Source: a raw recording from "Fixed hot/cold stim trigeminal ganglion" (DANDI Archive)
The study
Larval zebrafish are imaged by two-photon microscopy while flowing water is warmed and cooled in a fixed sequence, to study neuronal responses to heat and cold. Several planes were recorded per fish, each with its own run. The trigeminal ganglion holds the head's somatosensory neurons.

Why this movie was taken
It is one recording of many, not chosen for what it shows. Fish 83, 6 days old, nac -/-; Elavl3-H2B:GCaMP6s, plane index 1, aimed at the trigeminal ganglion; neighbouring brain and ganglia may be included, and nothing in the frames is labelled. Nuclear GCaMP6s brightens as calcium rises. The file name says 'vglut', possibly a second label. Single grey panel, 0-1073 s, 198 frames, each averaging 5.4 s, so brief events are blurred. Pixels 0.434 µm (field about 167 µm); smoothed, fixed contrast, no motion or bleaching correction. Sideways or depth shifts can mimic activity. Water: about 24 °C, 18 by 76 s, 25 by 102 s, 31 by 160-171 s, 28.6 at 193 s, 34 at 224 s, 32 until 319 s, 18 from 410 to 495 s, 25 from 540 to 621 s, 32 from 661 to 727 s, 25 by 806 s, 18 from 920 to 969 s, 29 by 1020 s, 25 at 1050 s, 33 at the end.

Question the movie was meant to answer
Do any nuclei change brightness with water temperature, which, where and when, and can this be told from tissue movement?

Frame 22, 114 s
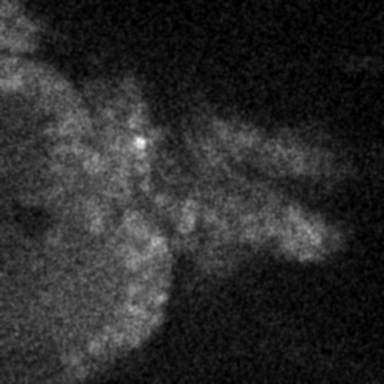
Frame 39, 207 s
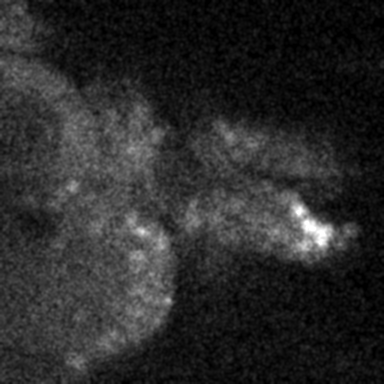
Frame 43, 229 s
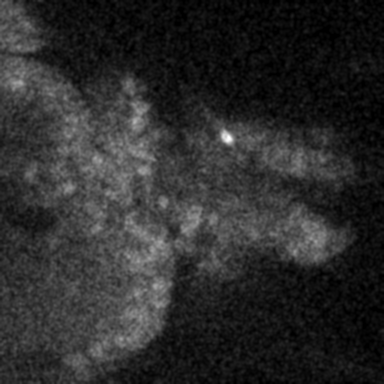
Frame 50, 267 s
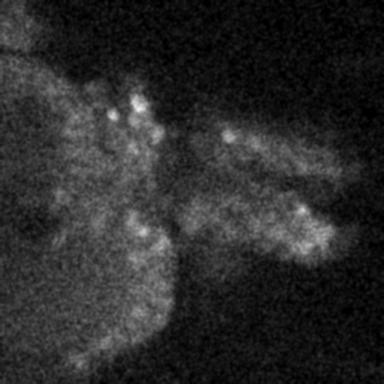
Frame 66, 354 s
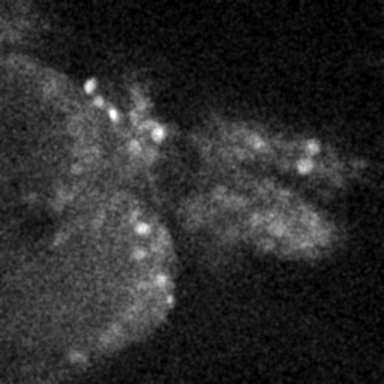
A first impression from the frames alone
A cluster neuron active after rewarming to about 25 °C and repeatedly lost with further heating. Seen: a bright nucleus occupies almost the same place at 114-153 s, 539-610 s and 1008-1062 s, each after rewarming from 18 °C. It is dim or gone at 207 s, weak by 643 s, and falls from brilliant to moderate between 1062 and 1073 s, each time as water warms toward 30 °C or more. The plane at 153 s resembles that at 207 s, and brightness persists at 610 s although the tissue has crept back, so drift is not a full explanation. The same place is not the brightest at 795-855 s, when 25 °C is reached by cooling. Inference: the cell may be excited by rewarming and suppressed by heat, a sign opposite to the oval's tip. The notes treated its losses as ambiguous.

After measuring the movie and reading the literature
A nucleus missing in hot water, beyond drift
In one zebrafish larva, one nucleus beside the head's sensory ganglia was bright after each of three rewarmings from cold water, but was missing in both later hot spells when the drifting tissue had returned to about the depth where it should have been visible.

The decisive test, a volume recording with a calcium-independent nuclear marker, cannot be run on this single plane. What follows concerns one nucleus in one fish.

The tissue moves in depth with nearly every thermal step, so a nucleus can seem to respond simply by entering the plane. This one stands at the same place, with the same pale neighbour, after 3 of 3 rewarmings from 18 °C. A different, cold-period nucleus lies nearby, and both appear in frame 99. No other site in the movie has this time course at comparable strength.

Depth explains most of what the first reader saw. Surrounding tissue alone predicts the nucleus's brightness in frames below 28 °C with r about 0.9. The dip at 643 s recovers while the water is still heating, and the loss after 1008 s falls at the deepest excursion. The claim that it fades toward 30 °C is wrong: it is bright at 28-30 °C in frames 29-30, 185-186 and 196-197, and still clear at 31.5 °C once.

Some heat effect remains. In 2 of 2 sustained hot passes (frames 42-48 and 122-126) tissue structure predicts 0.42-0.56, but 0.03 and 0.09 were measured, in 18 of 18 analysis variants. None of 421 control positions fell as short, including 79 whose visibility was itself well predicted. A landmark beside it is visible in frames 124-125 while it is not.

Several measurements count against a simple reading. Hot matches are looser than cool ones in some feature sets, and the bright reference frames come mainly from one 25 °C period. At the edge of the depth band the model predicts too little, in frames 29-30, 120-121 and 196-198; in the last of these the nucleus is still 0.25 at 32.6 °C. Frames 39-41 are uninformative. Frames 36-38 are dim at temperatures where frames 29-30 were bright, so there is lag or adaptation rather than a threshold. Cold silence rests on 18 of 18 roughly matched frames, but all at that unreliable edge; cooling through 25 °C is untestable.

I infer that sustained heat probably lowers this neuron's calcium (0.6). Whether heat inhibits it or its warming response ends is untested at 5.4 s per frame with a slow nuclear indicator. Averaging and smoothing cannot remove a nucleus for half a minute, but a single optical section could if the cluster deforms locally.

Five other fish gave 0 clear repeats. The nearest paper opened describes mouse cool fibres silenced by warming; unlike this nucleus, they rise with cooling. The most relevant zebrafish paper could not be opened.

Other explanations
1. Depth movement alone, including local deformation that hides this cell when hot: about 0.35. For: depth explains CV r about 0.9; drift is locked to the protocol here and in fish 53; the model fails at the band edge; frames 187-190 are dim at 28-29 °C. Against: 2 of 2 hot passes lack it in all 18 variants, including left-lobe features with distances 0.6-1.5; the neighbouring landmark stays visible.
2. Within the calcium explanation: a response to moderate warming that ends or adapts, not inhibition by heat, about 0.35. For: bright to 30-31.5 °C while heating, then dim. Against: bright for about 90 s at a steady 25 °C. Active suppression gets about 0.25. The data do not separate them.
3. Different nuclei at one place in different periods: about 0.1. For: other nuclei lie within about 10-15 px at other depths. Against: position and neighbours match in 3 of 3 episodes.
4. Direct thermal dimming of GCaMP: under 0.05 as sole cause. Against: controls show no comparable loss and the nucleus is still 0.39 at 31.5 °C.
5. Processing: 13-frame averaging, smoothing and fixed contrast could blur timing and smear motion, but cannot by themselves remove one nucleus over 30-60 s. A single optical section can, which is rival 1.

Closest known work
Nearest opened: PMC7272120 (passages), mouse forepaw C-fibres. Same: ongoing activity of some somatosensory fibres is suppressed by warming, others are excited by warming. Differs: the suppressed fibres increase with cooling, whereas this nucleus is dark in roughly matched cold frames; species, site and method differ. Left as new: at most one candidate cell in a larval fish, unrepeated.

PMC12151342 (opened, passages), larval zebrafish temperature and behaviour: no such nucleus in the passages read; it leads to PMC5985529.

PMC5985529, larval zebrafish heat-swimming circuit: tried, not in the open collection. From memory it reports heat ON and OFF trigeminal types, which would make a heat-loss cell ordinary; untested.

PMC10849089: wrong lead, opened as an epilepsy paper. PMC10310322: not opened.

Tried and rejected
- Rigid-shift correction: does not correct depth.
- Raw frame correlation: nearest frames dominated by noise and mixed dark/bright states; not used as evidence.
- 153 s v 207 s pair, 643 s dip and 1008-1040 s gap as proof of heat suppression: rejected, explained by focus or poorly matched.
- A fixed heat threshold: rejected, since brightness at 29-31.5 °C depends on history and on depth.
- Peak tracker in cold frames: jumps to neighbouring nuclei; fixed ROI used.
- Candidates in fish 45 and 53 as repeats: mostly depth-driven, or at another site.
- Controls were mostly dimmer than the nucleus; a control of equal brightness and thinness was not available.

